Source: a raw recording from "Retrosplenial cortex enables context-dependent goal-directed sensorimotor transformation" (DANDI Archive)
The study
Thirsty head-fixed mice lick for water within 1 s of a 3 ms whisker deflection, rewarded in only one of two background noises; licking after a 10 ms tone is always rewarded. The authors ask how context changes cortical activity from sensation to movement.

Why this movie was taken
One of many sessions with a blue laser aimed at one cortical site per trial to excite inhibitory neurons. Awake mouse PB189 (VGAT-ChR2, inferred), left dorsal cortex through the skull, widefield; single cells unresolved. jRGECO1a: brighter means more population calcium, but blood volume also alters brightness, and any bright spot under the laser is a light artefact. One dF/F panel, -2.4% (black) to +7.3% (white); anterior right, lateral up, midline at bottom; top right is outside the brain. 0-19.9 s, 200 frames, 5 raw frames averaged each; pixels 27.8 µm. Four 5 s trials are joined, so it jumps every 5 s. Pink noise (whisker rewarded). Laser 1 s from each trial onset: 1 s, no stimulus, control site off left edge; 6 s, tone (lick ~6.3 s, water), x 61%, y 46%; 11 s, no stimulus, control site; 16 s, whisker, x 27%, y 60%. No lick response in the other trials. Whisker S1 is near (36,42), tongue/jaw S1 (61,41), retrosplenial (43,90). No haemodynamic or motion correction.

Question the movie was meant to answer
How does cortical signal change, where and when, around each stimulus, laser period and lick?

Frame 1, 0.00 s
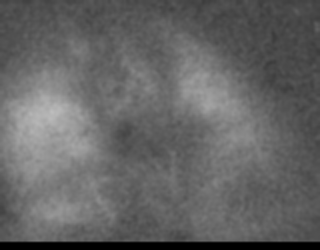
The left dorsal cortex of an awake, thirsty mouse is idling before any stimulus, and its activity is patchy. Posterior cortex, probably visual areas, and an anterolateral patch at tongue/jaw S1 extending toward frontal cortex carry the strongest jRGECO1a signal, a few percent dF/F. Whisker S1 is only intermediate, and the cortex just medial to it is lowest. Such uneven activity could reflect arousal, spontaneous whisking or mouth movements, but none of these is filmed, and a single frame cannot separate calcium from blood volume or a slow baseline offset.

jRGECO1a reports summed calcium from many neurons and their processes. In other work, a whisker deflection reaches whisker S1 through the thalamus within tens of milliseconds, then spreads to whisker S2 and motor cortex; licking engages tongue/jaw and frontal motor areas. Pink noise here means a whisker lick would be rewarded, so context could alter the link between sensation and action.

The laser tests which sites matter: ChR2, inferred to be in VGAT interneurons, should make them release GABA and silence nearby pyramidal cells. The first laser period, at 1 s, hits an off-cortex control site with no stimulus, so it should show what light and spontaneous fluctuation alone produce.

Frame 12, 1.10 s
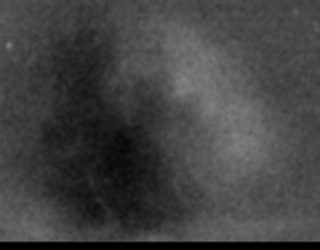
Posterior and medial cortex abruptly lose calcium signal around laser onset. The posterior patch, probably visual areas, stays strong to 0.7 s and eases slightly by 0.9 s; by 1.1 s it has fallen from roughly +3% to below zero. The trough extends medially into retrosplenial cortex and is deepest medial to whisker S1. Frontal and anterolateral cortex keep their signal, and the area outside the brain barely changes, so a uniform illumination change is unlikely.

A fall within about 0.2 s is too fast for blood volume to explain easily and suggests a sharp drop in population firing. In four of six control-site trials in other recordings, posterolateral cortex lost signal similarly after light onset, while a calcium-insensitive mouse showed no such step, so the light probably contributes here. Stray blue light may have driven ChR2 interneurons, although the least dark posterior cortex lies nearest the laser; a response to seeing the flash, or a coincident quiet phase, is also possible.

Before the laser, the anterolateral patch faded by 0.2 s and returned by 0.7 s, so it was fluctuating rather than a fixed offset.

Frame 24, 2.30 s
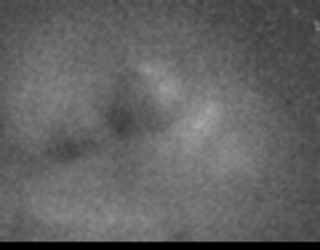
Posterior cortex, probably visual areas, flickers on and off within a mostly low state while the light is on, then recovers abruptly as it ends. Its jRGECO1a signal is back slightly above baseline at 1.2 s, falls to about -2% at 1.3 s, then swings by about 1% from frame to frame and reaches the display floor at 2.0 s. It jumps about 2% by 2.1 s, and by 2.3 s only two weak troughs remain. A small fixed spot near the posterior edge, probably scattered laser light, is full until 2.0 s and fading at 2.1 s, so recovery coincides with laser offset. That strengthens a link to the light, through stray ChR2 activation or the mouse seeing the flash. Renewed pyramidal firing, perhaps with rebound, could explain the speed.

The near-recovery at 1.2 s and the flicker mean firing was not held off steadily. The deepest point also shifts posteriorly, while cortex medial to whisker S1 regains signal by 1.5 s with the light still on. Fixed local inhibition alone would not predict this, so spontaneous network activity, perhaps rhythmic but sampled too coarsely to time, probably overlaps it.

By 2.3 s, small active patches stand out anterior to whisker S1 and near tongue/jaw S1. With no lick response in this trial, they may reflect spontaneous whisker or mouth movement.

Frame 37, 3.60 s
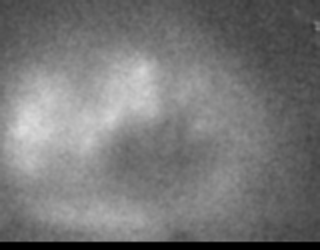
With the laser off and no stimulus, the left cortex goes through large spontaneous swings rather than settling to a baseline. By 2.5 s, posterior cortex, probably visual areas, and a band anterior to whisker S1 reaching tongue/jaw S1 regain calcium. A focus at whisker S1 then appears at 2.6 s and strengthens to about +5% by 2.9-3.1 s. Posterior cortex dims first, at 3.1 s, while whisker S1 is still at its peak; whisker S1 follows at 3.2 s. The posterior loss leaves a focal dip ringed by active cortex, still about 1% above baseline, so those cells quieten rather than fall silent. Cortex between whisker S1 and tongue/jaw S1 flares above +6% at 3.4 s, and by 3.6 s activity spans whisker S1, posterior cortex and, more weakly, retrosplenial cortex.

Such reversals within 0.2 s suggest populations changing their firing together, too fast for blood volume alone. Self-generated whisking or facial movement could drive the somatosensory foci, but internally generated waves are equally possible. Cortex medial to whisker S1 mostly stays low.

The 3.2 s dip needed no light, but it is far shallower than the posterior drop during the laser, so it says little about that drop's cause.

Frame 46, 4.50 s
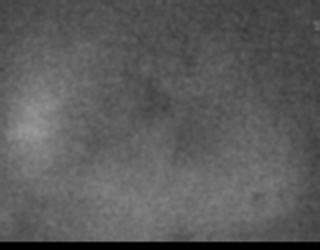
The left cortex falls from its widespread active state in stages, and activity shifts from lateral to medial areas before fading. By 3.8 s anterolateral and frontal cortex lose calcium along a sharp border, while posterior cortex and whisker S1 stay active. Two compact foci stand out at 4.0 s, one just anterior to whisker S1 and one at tongue/jaw S1, and weaken by 4.2 s. Retrosplenial cortex then jumps from about 1% to more than 3% in one frame at 4.3 s, medial frontal cortex brightens with it, and both stay high at 4.4 s while lateral cortex falls. By 4.5 s most cortex is declining toward baseline, with posterior cortex, probably visual areas, still the most raised.

The paired foci suggest somatosensory populations active together, perhaps from a brief facial movement without a lick response. The medial shift could reflect a different, internally driven network or arousal with a small body movement, which a faint dark streak at the brain edge at 4.3 s hints at; blood volume alone would hardly move this fast.

Cortex medial to whisker S1, low since about 2 s, joins the medial rise, so its low signal was not simply a fixed offset.

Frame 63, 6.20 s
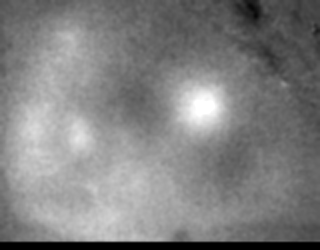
The tone trial recruits posterior and medial cortex broadly, just before the mouse's recorded lick at ~6.3 s. The second trial starts with strong activity in posterior cortex, probably visual areas, and near whisker S1. By 5.4 s tongue/jaw S1 falls low without any laser, and by 5.9 s most cortex is quiet. From tone onset, jRGECO1a climbs together in posterior, retrosplenial and posterolateral cortex, exceeding 3.5% by 6.2 s. The posterolateral part, possibly auditory cortex hearing the tone, also lights up in another tone trial of this mouse. Arousal or preparation to lick could drive the rest.

The bright core at tongue/jaw S1 is laser light, so inhibition there cannot be read. Cortex on either side of it, anterior to whisker S1 and in medial frontal cortex, is slightly below baseline at laser onset and joins the rise late and weakly, at about +1.3% by 6.2 s. Interneurons nearby may restrain these areas, or they may simply have started low. Scattered light and movement, suggested by dark streaks at the brain edge from 6.1 s, may inflate the rise. In a calcium-insensitive mouse, however, a tone and lick raised these areas only by about 1%, so much of the rise is probably neural.

Posterior cortex rises with this laser, unlike at 1.1 s, but the tone, the approaching lick and a different laser site prevent any test of a flash response.

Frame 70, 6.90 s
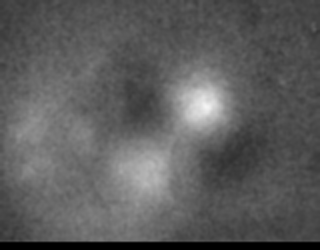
The tone trial's cortical activity narrows after the recorded lick (~6.3 s), from a broad posterior and medial rise to a focus between whisker S1 and the midline, probably limb or trunk S1. This focus appears at 6.3 s, dips at 6.4-6.5 s, then returns at 6.6 s and still stands out at 6.9 s, now broader, as posterior and retrosplenial cortex lose jRGECO1a signal. A focus in this region also follows tone-triggered licks in other trials of this mouse, but no such rise follows a lick in a calcium-insensitive mouse. It is therefore probably real firing, perhaps sensory feedback from posture or limb movement while drinking, though the body is not filmed.

Cortex anterior to whisker S1 and medial frontal cortex, on opposite sides of the laser, stay lower than their surroundings throughout the light; by 6.9 s the first is back at baseline and the second just below it. Inhibition spreading from the silenced site, or lost excitatory drive, could explain these troughs, since photoinhibition is known to reach about 1 mm beyond the directly driven interneurons (PMC6892606). A late blood-volume increase may also contribute.

The dark edge streaks weaken at 6.4 s, return, then fade from 6.8 s alongside the broad signal, so movement probably added to that rise. The limb/trunk focus outlasts them. The laser core also dims, so scattered light may be falling too.

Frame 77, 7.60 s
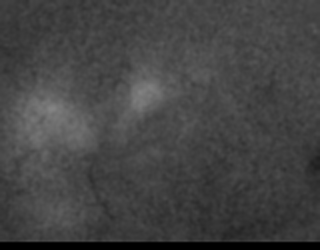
Cortex beside the silenced site regains calcium signal as the laser ends at about 7 s, while the broad post-lick activity dies away. The troughs in cortex anterior to whisker S1 and in medial frontal cortex remain at 7.0 s but fill by 7.1-7.2 s, so lifted inhibition or restored excitatory drive now explains them better than slow blood volume.

A wide glow at tongue/jaw S1 outlasts the sharp core until 7.4 s and is gone by 7.6 s. It could be rebound firing or drinking-related input, but a laser ramp-down or the known brightening of jRGECO1a by blue light could also produce it.

The limb/trunk focus fades from 7.0 s and is lost by about 7.5 s, perhaps as a body movement ends. By 7.6 s, the former trough anterior to whisker S1 holds a compact active focus, and posterior cortex, probably visual areas, has brightened again. Both resemble the spontaneous pattern at 4.0 s, so rebound is not required. A thin dark vessel, clearer from 7.4 s, means movement or blood volume may contribute to the general dimming.

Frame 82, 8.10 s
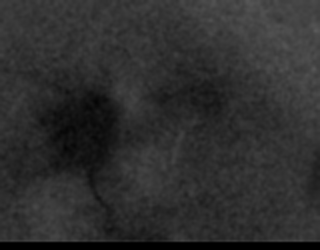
Retrosplenial cortex, then posterior cortex, probably visual areas, drop into quiet states within about 0.4 s, with no laser scheduled. At 7.7 s posterior cortex is still active while retrosplenial signal is already slightly low. At 7.8 s retrosplenial cortex plunges to the display floor near the midline, and the posterior patch shrinks to a band. Only a small focus marks that band's anteromedial end at 7.9 s, as retrosplenial cortex partly recovers. A posterior trough then takes over, near -1.8% by 8.0-8.1 s, while retrosplenial cortex dips again to about -1.5%. Posterior retrosplenial cortex, by contrast, stays near baseline across a sharp border with the posterior trough. These populations probably fall quiet as separate but neighbouring networks, medial first, and do so without light.

The focus anterior to whisker S1 spreads toward tongue/jaw S1 at 7.8 s, then fades to a trace beside whisker S1. Tongue/jaw S1 falls low from 7.9 s, possibly after drinking-related input ends, though it also dipped before its laser, at 5.4 s. The darker vessel leaves some blood-volume or movement contribution possible, and may deepen the general dimming, but the regional speed favours reduced firing.

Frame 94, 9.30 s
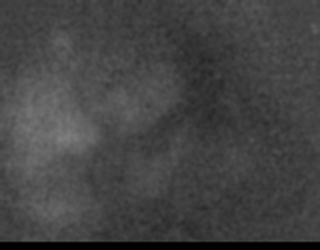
Posterior cortex, probably visual areas, goes through repeated off-states and then rebounds, with no laser or scheduled stimulus. Its trough reaches the display floor (-2.4% or lower) at 8.2 s, eases at 8.3 s, and returns to the floor at 8.4 s. It partly recovers at 8.5-8.6 s, then deepens to the floor again at 8.7-8.8 s, briefly taking in posterior retrosplenial cortex. Most of it lifts by 8.9 s, and by 9.3 s the same region is active at about +2%. The dark vessel fades before the last trough, so movement or blood volume explains these repeated drops less well than synchronized losses of firing.

Somatosensory cortex follows a different course. A focus near whisker S1 appears at 8.5 s, strengthens at 8.6 s and is lost at 8.7 s; a thinner streak medial to tongue/jaw S1 at 8.5 s follows a vessel, so little of it can be read as firing. A broader patch between whisker and tongue/jaw S1 flares at 8.9 s. By 9.1 s it gives way to an anterolateral trough including tongue/jaw S1, which weakens but persists at 9.3 s.

Brief whisker or body movements could drive these foci, but internal switching is equally plausible. Drops this deep without light show that a posterior off-state does not require a laser, although a laser could still trigger one.

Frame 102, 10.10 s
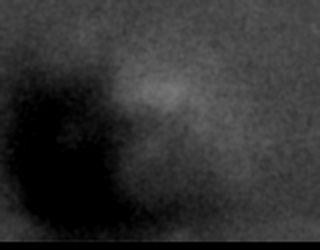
The second trial ends with activity moving off posterior cortex, probably visual areas. At 9.4 s that region is raised, with foci at whisker S1 and probable limb/trunk S1. By 9.6 s the signal has withdrawn to its rim, and by 9.7 s a trough opens inside. At 9.8 s a focus beside whisker S1 borders a deep trough reaching toward tongue/jaw S1, while medial cortex rises. This sharp division suggests neighbouring networks switching separately.

The third trial begins at 10.0 s, so the change from 9.8 s is a cut between recordings. Within the new trial, posterior cortex falls from slightly below baseline to the display floor by 10.1 s, and retrosplenial cortex dims too. Cortex anterior to whisker S1 stays active. The laser is still 0.9 s away, so a spontaneous loss of firing is likely, though the speed is near the limit of jRGECO1a decay and movement may contribute. This low start will complicate the 11 s control comparison.

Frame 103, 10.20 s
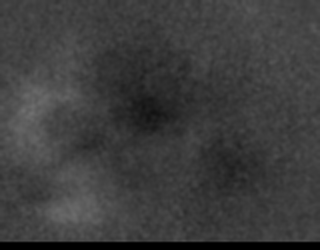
Posterior cortex, probably visual areas, rebounds within one 0.1 s step, with the laser still about 0.8 s away. Its jRGECO1a signal climbs from the display floor to around baseline, reaching roughly +1% at the posterior rim and in a focus near the midline, behind retrosplenial cortex. Retrosplenial cortex returns to baseline too. Many neurons resuming firing together could do this, since the indicator rises quickly.

Cortex just anterior and medial to whisker S1 reverses the other way, from active to about -1.5%, and a weaker trough opens in medial frontal cortex. This near exchange fits posterior and somatosensory networks alternating, although one swap does not prove they suppress each other.

The somatosensory fall is close to the limit of jRGECO1a decay, so movement may contribute; blood volume is too slow. The deep posterior trough was brief, so my warning about a low start before the 11 s control was premature.

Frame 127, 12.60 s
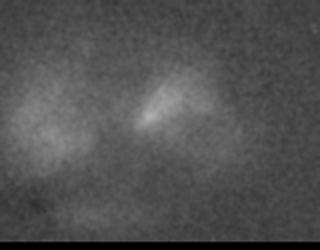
Posterolateral cortex falls silent right at the onset of the second control laser, as it did at the first. Before the light, posterior cortex has already dipped repeatedly: to about -1.7% at 10.4 s, and again by 10.6 s in a trough posteromedial to whisker S1, while retrosplenial cortex and a band medial to tongue/jaw S1 are raised. At laser onset most cortex is slightly below baseline, apart from a focus at whisker S1. By 11.1 s posterolateral cortex, probably visual and auditory areas, has dropped to the display floor, deepest a little away from the scattered-light spot. It stays low while more medial posterior cortex recovers from 11.2 s and becomes active by 11.5-11.7 s.

An onset-locked drop in both control periods, also seen in most control-site trials of other recordings but not as a step in a calcium-insensitive mouse, makes a light effect likely. Stray ChR2 activation and seeing the flash remain alternatives, and the unlit troughs show that spontaneous off-states could add to it. Most of the posterolateral trough lifts by 11.8 s with the spot still present, so the inhibition is not rigid; a weak remnant disappears only at 12.1 s, as the spot does.

After the light, posterior cortex becomes broadly active. A strong focus lateral to the line between whisker and tongue/jaw S1 at 12.2 s becomes an oblique band anterior to whisker S1 by 12.6 s, near +4%. Facial movement without a lick response, or post-suppression rebound, could contribute.

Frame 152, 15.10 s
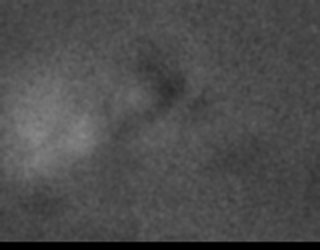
Left cortex stays spontaneously active for the rest of the no-stimulus trial. At 13.0 s jRGECO1a signal forms one continuous arc from posterior cortex, probably visual areas, through whisker S1 to tongue/jaw S1, so posterior and somatosensory networks can fire together; the alternation I proposed at 10.2 s is not a rule. The anterior arm fades by 13.4 s while posterior cortex stays raised, and somatosensory foci keep relocating until a compact one marks whisker S1 at 14.7 s. With no whisker stimulus, self-generated whisking or internal activity could drive it; post-laser rebound explains such shifting activity poorly. Activity then widens: a focus flares anterolateral to whisker S1 at 14.8 s, and by 14.9 s posterior cortex and tongue/jaw S1 are both active, with a small trough between them. Posterior retrosplenial cortex falls at 13.0, 13.8 and 14.4 s but recovers between, apparently independently of its active neighbour.

The whisker trial begins at 15.0 s, so any difference from 14.9 s is a cut. The mouse again starts with posterior cortex broadly raised and a focus near the coming laser site, whereas cortex anterior to whisker S1 is low. By 15.1 s this pattern is weaker. Such an uneven starting state must be considered when reading the 16 s response.

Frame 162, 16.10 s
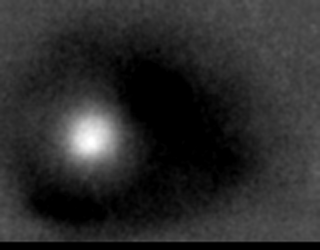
Left dorsal cortex drops into its broadest low state yet as the laser and whisker deflection arrive, and whisker S1 shows no evoked calcium rise. Its signal stays below baseline, changing by only about +0.2% in the first tenth of a second; in another trial of this mouse, with the laser off the cortex, a deflection raised whisker S1 by about 1.7% at once. Part of this low state predates the light: whisker S1, the cortex anterior to it and medial frontal cortex fell together at 15.4 s, recovered by 15.6 s, then formed a low arc again by 15.9 s. Since whisker S1 and frontal motor cortex are known to be connected, this may be a shared spontaneous off-state.

What is new by 16.1 s is the loss of retrosplenial cortex, raised at 15.9 s but now near the display floor posteriorly, while the arc deepens and widens until about half the cortex is more than 1% below baseline. ChR2-driven interneurons could silence the laser site, probably posterior parietal or medial visual cortex, and deprive connected areas of excitation. The bright core itself is light artefact.

Blood volume is too slow for this, but movement may contribute, as the fall approaches jRGECO1a's decay limit. With whisker S1 already low, the missing response cannot be assigned to the laser alone.

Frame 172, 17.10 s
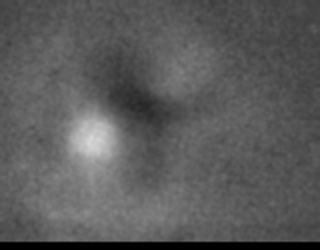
Light-driven inhibition now probably accounts for a persistent low zone around the laser site, while more distant cortex recovers before the light ends. Frontal and medial frontal cortex regain most of their jRGECO1a signal by 16.3 s, so their earlier loss was brief and I tied it too readily to lost input from the silenced site. Posterior retrosplenial cortex stays near the display floor until 16.7 s apart from a slight lift at 16.5 s, then partly recovers by 16.9 s. A ring around the laser artefact remains low, deepest just anterior to whisker S1. Such spread fits photoinhibition in other mice, which reduces firing about 1 mm beyond the interneurons the light drives (PMC6892606).

Whisker S1 climbs from about -1% to slightly above baseline by 16.3 s, but cortex at the same distance on other sides of the laser climbs with it. Scattered light or general recovery therefore explains this better than an evoked response, and its low start and inhibition remain inseparable.

Near tongue/jaw S1, a weak focus appears at 16.9 s without a lick response, perhaps reflecting orofacial movement. By 17.1 s, as the laser ends, posterior and retrosplenial cortex rise above baseline, consistent with released inhibition or spontaneous reactivation. Cortex just anterior to whisker S1 lags below baseline. The fading glow at the laser site could be rebound, residual light or blue-light brightening of jRGECO1a.

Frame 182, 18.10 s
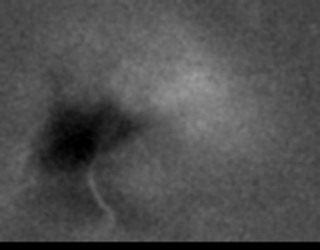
Left cortex rebounds broadly after the laser, then loses activity around the former laser site. At 17.3-17.4 s posterior cortex is raised and tongue/jaw S1 forms a strong focus. Whisker S1 lags between them, the lowest point in this region, but it too has risen above baseline, and cortex just anterior to it recovers to about +2%. Released inhibition could allow this, and rebound excitation is known to follow photoinhibition in other mice (PMC6892606). Similar activity arose without light, however, and the tongue/jaw focus may reflect facial movement although no lick response followed the whisker deflection.

The compact glow merges into its surroundings by 17.3 s, about 0.2 s after the light. That is no faster than jRGECO1a can decay (half-decay 0.11-0.18 s in Thy1 mice, PMC6181368), so residual light, photobrightening and brief rebound stay unseparated. At tongue/jaw S1 the glow lasted until about 7.5 s, hinting that it included extra firing there.

Most of the rise collapses by 17.8 s. The remaining trough spreads posteriorly at 17.9 s and reaches the display floor around the former laser site by 18.1 s, while tongue/jaw S1 reactivates. With the light off a second, this resembles earlier spontaneous off-states, though delayed post-inhibition silence is possible. A vessel bright since 17.3 s may signal constriction or movement, but the trough deepens too quickly for blood volume alone.

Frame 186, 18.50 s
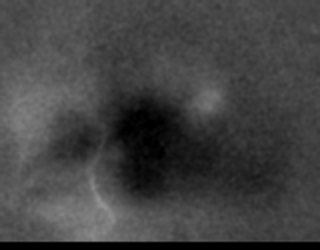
Left cortex passes through another brief off-state, and its silent zone moves anteriorly, away from the former laser site. By 18.3 s the trough has two lobes, one around that site and one just anteromedial to whisker S1, while retrosplenial cortex partly recovers. Both lobes deepen and join at 18.4 s, when posterior cortex hits the display floor and posterior retrosplenial cortex falls again. One frame later those two regions rebound above baseline, leaving only a weak trough near the laser site, while silence settles in probable limb/trunk S1 and reaches medial frontal cortex. Such an exchange fits neighbouring networks switching separately, and makes the delayed post-inhibition silence I suggested less likely as the sole cause.

Tongue/jaw S1 contracts to a focus, nearly fades at 18.4 s, then regains a small one; a brief posterolateral focus also appears at 18.3 s. Unfilmed facial movement could contribute. The persistent bright vessel leaves some blood-volume or movement contribution, but these reversals are too fast for blood volume alone.

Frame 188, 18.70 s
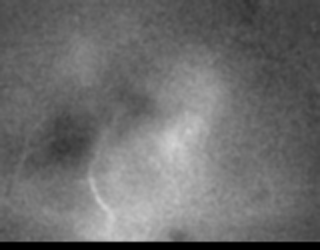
Somatosensory and medial cortex switch from silence to strong activity within 0.2 s, long after the laser and with no scheduled stimulus. The activity spreads from lateral to medial: by 18.6 s the tongue/jaw S1 focus has grown into a band reaching probable limb S1, and by 18.7 s that region is near +5% after starting close to the display floor. Retrosplenial and medial frontal cortex rise too. Local excitatory spread or a body movement engaging face then limb could produce this sequence. Faint new dark streaks at the brain edge and sharper vessels favour movement, which may also inflate the signal.

Posterior cortex, probably visual areas, loses its brief rebound at 18.6 s. Cortex just beside the former laser site deepens then and is only back near baseline at 18.7 s, so the silence had not simply moved away from it, as I suggested at 18.5 s. Cortex at and just anterior to whisker S1 climbs by about 2% but starts low, so it reaches only about +1% at its weakest point: it shares in the rise without leading it.

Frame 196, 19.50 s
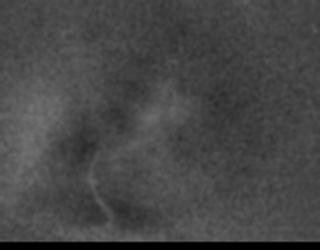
A brief, almost cortex-wide activation peaks and then contracts onto body somatosensory cortex. At 18.8 s probable limb/trunk S1 reaches the display ceiling (+7.3%), and posterior, medial frontal and, more weakly, whisker S1 and nearby anterior cortex rise too. Dark edge streaks are strongest then, so an unfilmed movement probably drives or inflates part of this rise. At 18.9 s a second focus, near +7%, flares just posterior to tongue/jaw S1 while the limb/trunk focus holds, so face and body representations are active together rather than one simply handing over to the other.

The streaks are gone by 19.0 s, yet the limb/trunk focus persists, favouring real firing. By 19.2 s its centre has drifted about 0.6 mm posteromedially, perhaps from forelimb toward hindlimb/trunk representation during a body movement, while a weaker patch remains near tongue/jaw S1.

By 19.4-19.5 s the activity has collapsed, part of retrosplenial cortex slips below baseline, and posterolateral cortex, probably visual areas, stays raised. At 19.5 s a weak trough occupies the former laser site again. The site rose at 18.8 s, so it can activate; lasting suppression is unlikely. The vessel also dims, leaving a blood-volume contribution possible.

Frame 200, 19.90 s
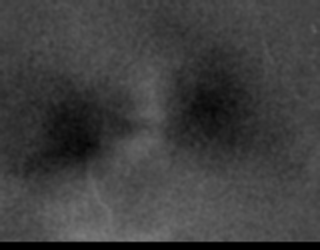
Posterior and medial cortex drop into another brief off-state, then separate: by 19.6 s posterior cortex, probably visual areas, and posterior retrosplenial cortex reach the display floor. Retrosplenial cortex rebounds above baseline one frame later, dips weakly at 19.8 s and recovers, while a trough persists around the former laser site. That site was also low before light at 10.6 s, so a recurring local off-state explains this at least as well as delayed inhibition. The 0.1 s fall is near jRGECO1a's decay limit, so movement may contribute.

Somatosensory cortex switches just as fast. A weak focus between whisker and tongue/jaw S1 vanishes by 19.7 s, and a stronger one flares just lateral to it at 19.8 s, perhaps with an unfilmed facial movement. By 19.9 s it has faded to a weak band between two deep troughs, one including tongue/jaw S1.

These unprompted swings rival the stimulus- and laser-period changes, so isolating those effects requires averaging many trials.

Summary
Cortical populations share excitation through local and long-range connections, and jRGECO1a reports their summed calcium. ChR2-driven interneurons should release GABA and silence nearby pyramidal cells. Over this movie the awake left cortex never held a steady baseline. Posterior cortex, probably visual areas, repeatedly fell silent and recovered within a few tenths of a second, at control-laser onset (1.1, 11.1 s) and without light (8.2-8.8, 10.1, 18.4, 19.6 s). Somatosensory foci came and went, sometimes together with posterior activity (13.0 s). In the tone trial, posterior and retrosplenial cortex rose by 6.2 s; after the recorded lick, activity narrowed to probable limb/trunk S1 (6.6-6.9 s). Troughs beside the laser filled as it ended (7.1-7.2 s). In the whisker trial, a low state that began before the light broadened at 16.1 s; distant cortex recovered first, while a zone around the laser stayed low until about 17.1 s. A near cortex-wide activation peaked at 18.8-18.9 s, perhaps with movement.

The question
The movie answers this only partly. It shows where and when signal changed, but rarely why. Both control lasers brought a posterior or posterolateral drop within about 0.1-0.2 s. Four of six control-site trials in other recordings did likewise, and a calcium-insensitive mouse showed no such step. A light effect, through stray inhibition or seeing the flash, is therefore likely, although equally deep unlit troughs (8.7, 10.1 s) prevent certainty for a single trial. The tone trial shows a broad rise before the lick (6.2 s) and a limb/trunk focus after it; both recur in this mouse's other tone trials, but tone, preparation, laser and movement overlap. Whisker S1 showed no clear evoked rise (16.0-17.1 s), though another trial of this mouse did show one; its low starting state and the inhibition cannot be separated. Persistent low zones beside both on-cortex lasers are the best evidence here for inhibition. Single trials, one noise context and uncorrected blood volume leave context effects unanswered.

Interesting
1. Posterior cortex switches off and rebounds without scheduled stimuli, sometimes several times in a row (8.2-9.3, 10.1-10.2 s). This could be a network off-state of quiet wakefulness. I am confident it recurs, but only moderately that it is neural. Silicon-probe recordings with pupil and face video, plus calcium-independent imaging, would test this, and shielding the eyes would show whether the control laser triggers it through vision.

2. Signal loss extends beyond the laser cores: troughs flank the tongue/jaw site and fill at its offset (6.0-7.2 s), and cortex anterior to whisker S1 stays low around the posterior site (16.1-17.1 s). Spreading inhibition or lost excitatory input could explain this, as photoinhibition in other mice outreaches the light by about 1 mm (PMC6892606). My confidence is moderate. Comparing laser powers, opsin-negative mice and spiking at several distances would separate light, inhibition and chance.

3. Activity spreads from tongue/jaw S1 to limb/trunk S1 (18.6-18.8 s), both flare together at 18.9 s, and the limb/trunk focus then drifts posteromedially and outlasts the movement streaks. It could track a movement passing from face to body, or spread within cortex. I am fairly sure of the sequence, unsure of the cause. Body video with somatotopic mapping, and silencing tongue/jaw S1 during such events, would distinguish them.

